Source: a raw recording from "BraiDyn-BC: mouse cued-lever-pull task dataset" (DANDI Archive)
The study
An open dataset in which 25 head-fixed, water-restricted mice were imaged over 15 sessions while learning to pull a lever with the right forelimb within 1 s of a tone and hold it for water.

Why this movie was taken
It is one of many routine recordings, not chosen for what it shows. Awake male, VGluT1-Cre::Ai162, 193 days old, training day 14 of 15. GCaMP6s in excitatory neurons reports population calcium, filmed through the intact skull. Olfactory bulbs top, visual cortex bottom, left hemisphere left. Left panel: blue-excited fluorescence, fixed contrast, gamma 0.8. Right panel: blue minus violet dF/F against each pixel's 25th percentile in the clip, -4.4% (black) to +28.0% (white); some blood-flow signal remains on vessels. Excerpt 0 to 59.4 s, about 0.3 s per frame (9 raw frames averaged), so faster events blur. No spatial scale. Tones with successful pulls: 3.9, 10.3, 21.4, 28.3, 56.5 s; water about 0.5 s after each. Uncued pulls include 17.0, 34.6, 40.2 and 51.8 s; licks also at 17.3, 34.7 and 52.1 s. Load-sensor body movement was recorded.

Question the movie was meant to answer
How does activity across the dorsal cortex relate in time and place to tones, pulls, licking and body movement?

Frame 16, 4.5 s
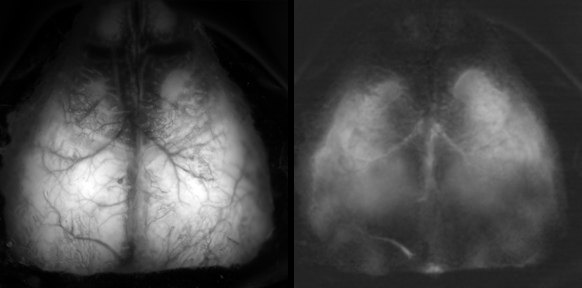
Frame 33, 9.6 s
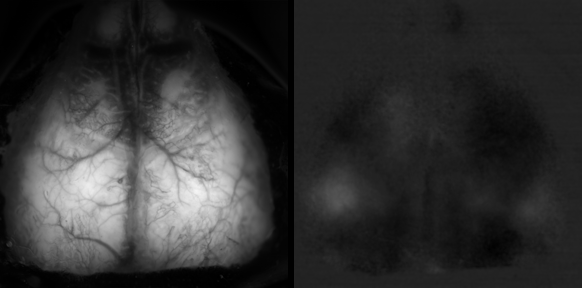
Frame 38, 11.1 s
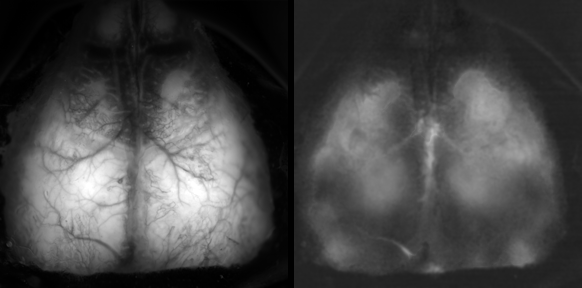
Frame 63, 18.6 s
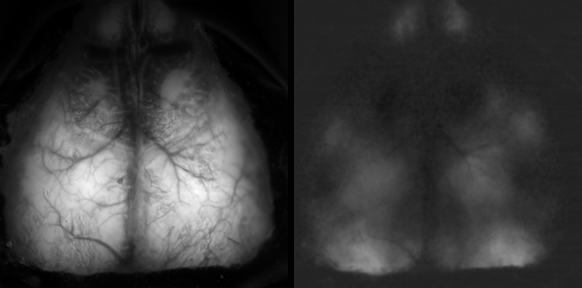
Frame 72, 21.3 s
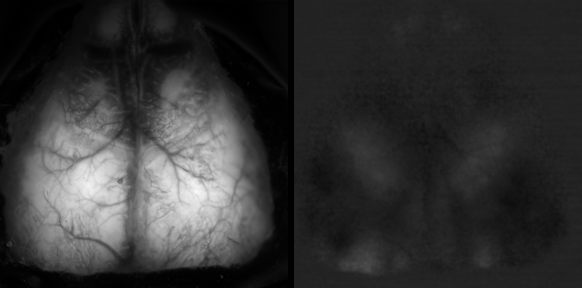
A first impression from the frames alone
Pulls with licking and pulls without listed licks engage opposite medial cortex: a medial trough versus medial recruitment. Seen: in tone trials (4.5, 11.1, 21.9, 29.1, 57.6 s) and in uncued pulls with licks (35.4, 52.5 s), lateral frontal and somatosensory cortex are strong, while an oval of medial frontal cortex beside the midline and retrosplenial cortex stay relatively low. In pulls with no listed lick (40.8, 43.2, 49.2 s) the medial frontal oval fills in right up to the midline and retrosplenial cortex joins. At 43.8 and 49.2 s the left medial frontal patch is even a local maximum, opposite the working forelimb. The notes call uncued pulls variable, but licking may sort much of that variety into two modes. Established: lateral frontal cortex contributes to licking, and medial frontal and retrosplenial cortex are strongly interconnected. Inference: a lick or consummatory mode may exclude the medial network, whereas lickless pulls may be exploratory or arousal-linked. Blood darkening beside the veins, or whisking, could mimic part of this. 53.1 s is a mixed case, because retrosplenial cortex rises within a licking episode.

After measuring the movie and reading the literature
Lickless pulls come with midline cortex surges
In one mouse's one-minute clip, all 4 separate lever pulls without a detected lick lit up the midline frontal cortex more, relative to the side frontal cortex, than any of 8 pulls with licking, but only 1 of 4 such pulls in other mice did, and similar surges also occur without any pull.

What is missing comes first: pulls could not be matched for arousal, whisking or effort, and the lick/lickless contrast did not reach significance outside the main clip (p = 0.13, 24 lick and 4 lickless pulls). The cause is therefore untested.

The contrast is real in this clip. All 4 isolated lickless pulls have a higher medial-to-lateral frontal ratio (0.70-0.98) than all 8 lick pulls (0.24-0.61). The description needs narrowing. Medial cortex does not fall during licking; it rises by several percent and is outpaced. Retrosplenial cortex joins in two of the three named lickless events, not at 49.2 s. The lickless maps also differ among themselves.

Could the processing have made it? Violet subtraction deepens the tone-trial contrast, but blue fluorescence alone shows it. Averaging to 0.3 s hides order and short licks. The percentile baseline shifts ratios when signals are small, so weak events are unreliable. A one-minute excerpt gives few lickless pulls, the main limit. Surface imaging cannot tell layers or cells apart.

Elsewhere, the licking half holds: 21 of 24 lick pulls in three other mice are below 0.58, with exceptions of 0.72, 0.77 and 0.90. Of 4 lickless pulls in other mice, only 1 exceeds its own animal's lick range. At rest in the same mouse, 8 of 10 exceed its highest task lick pull, though session and state differ.

Medial surges are not exclusive to pulls: 8 of 16 at rest, 6 of 13 in mouse 48 and 2 of 7 in mouse 127 occur away from pulls and licks. Against a free-running surge, the figures are 1 of 8 in the main clip and 0 of 11 in mouse 129. A shift test then went against my first account: medial signal beyond lateral exceeds chance at lickless pulls in 3 of 5 awake clips. At lick pulls it sits at chance in 4 of 4 task clips, never below it. So lickless pulls tend to bring a medial surge, while nothing shows licking suppressing medial cortex. Short uncued pulls differ when pooled (p = 0.017), but neither the main clip (p = 0.058) nor the others (p = 0.16) suffices alone.

Best account: the trained lick-and-pull act has a stereotyped lateral map, and a separate medial-retrosplenial or global surge accompanies many lickless pulls, probably through state or other movement. The nearest opened paper, PMC9671502, shows that context changes cortical activity around forelimb movements; the source ties retrosplenial activity to pupil. What remains new is the lick split, in one clip of one mouse. Full sessions with pupil and face video could decide it.

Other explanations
1. Licking actively excludes the medial network (the reader's reading). About 7%. For: 4 of 4 against 8 in the main clip. Against: medial residual is not below chance in any of 4 task clips; lick pulls with high MF (mouse 127 at 32.8 s 0.90 and 48.4 s 0.77; mouse 129 at 23.4 s 0.72); lickless pulls with low MF (mouse 48 at 37.6 s 0.42; mouse 129 at 16.9 s 0.25; rest 29.8 s 0.55, 38.8 s 0.60, and a 0.24 peak at 44.1 s).

2. Duration, cue, reward or effort. About 15%, may contribute. Short uncued pulls pooled still differ (14 lick, 7 lickless, p = 0.017), but not in the main clip alone (3 and 4, p = 0.058) or the other mice (11 and 3, p = 0.16). Every pooled p value leans on the main clip. Effort and load could not be matched.

3. Medial surges drive lickless, exploratory pulls. About 8%. For: above-chance coincidence. Untested: order is blurred at 0.3 s per frame.

4. Blood-flow or processing artefact. About 4%. Estimated violet (blue minus corrected) in tone trials is +1 to +3% medially and about 0 to -4% laterally, so correction deepens the contrast; blue alone keeps it (MF 8.5 / LF 19.2 at 4.8 s; 21.0 / 20.9 at 43.2 s).

5. Epileptiform flash at 43.2 s. About 1%. Single here, includes visual cortex; the events in PMC5604087 recur at >0.1 Hz and are typically absent there.

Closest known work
Nearest: PMC9671502 (opened, passages). Widefield imaging of self-initiated lever pulls with licks tracked; isolated paw movements and rewarded pulls have opposite pre-movement signals. Same: the accompanying context changes the cortical pattern of a forelimb act. Differs: decoding before movement, lick lockout left decoding times unchanged, no medial/lateral ratio found. Left as new: the lick split of pull maps in the main clip, and the medial-retrosplenial surge at lickless pulls.

PMC12307678 (source, opened): motor areas follow the pull, retrosplenial and visual follow the pupil. Differs: pulls averaged.

PMC8285666 (opened, passages): lick-related widefield activity in tongue-jaw motor cortex and ALM; global activation largely due to movements. Differs: no lever.

PMC5604087 (opened): epileptiform flashes; used for rival 5.

PMC7332290 (opened, passages): home-cage lick task; this split not found.

PMC11136495 (not opened; abstract): cortex samples a repertoire of activation motifs.

PMC6768091 and PMC5723385: not in the collection; untested leads.

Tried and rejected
- Chance coincidence of surges and lickless pulls, my own first account: rejected in 3 of 5 awake clips.
- My earlier 'two high, two low' for other mice was wrong: against each animal's own lick range only 1 of 4 is above (41.0 s, 1.69, with LF only 6%); 13.6 s (0.61) is inside mouse 129's range.
- Regression of MF on LF, licking and log duration (lick -3.9%): not relied on, since peaks were picked on MF+LF and events can share pulls.
- Baseline-subtracted ratios are unstable for closely spaced pulls.
- LF > 6% frame average shows no difference in mouse 48 (0.47 lick, 0.50 lickless).
- RSP/LF in short pulls: p = 0.052, not significant.
- ROIs were placed by eye using the main clip's variance map, so are not blind. P values are uncorrected for several tests.
- Searches on medial/default-mode antagonism returned mostly human fMRI.

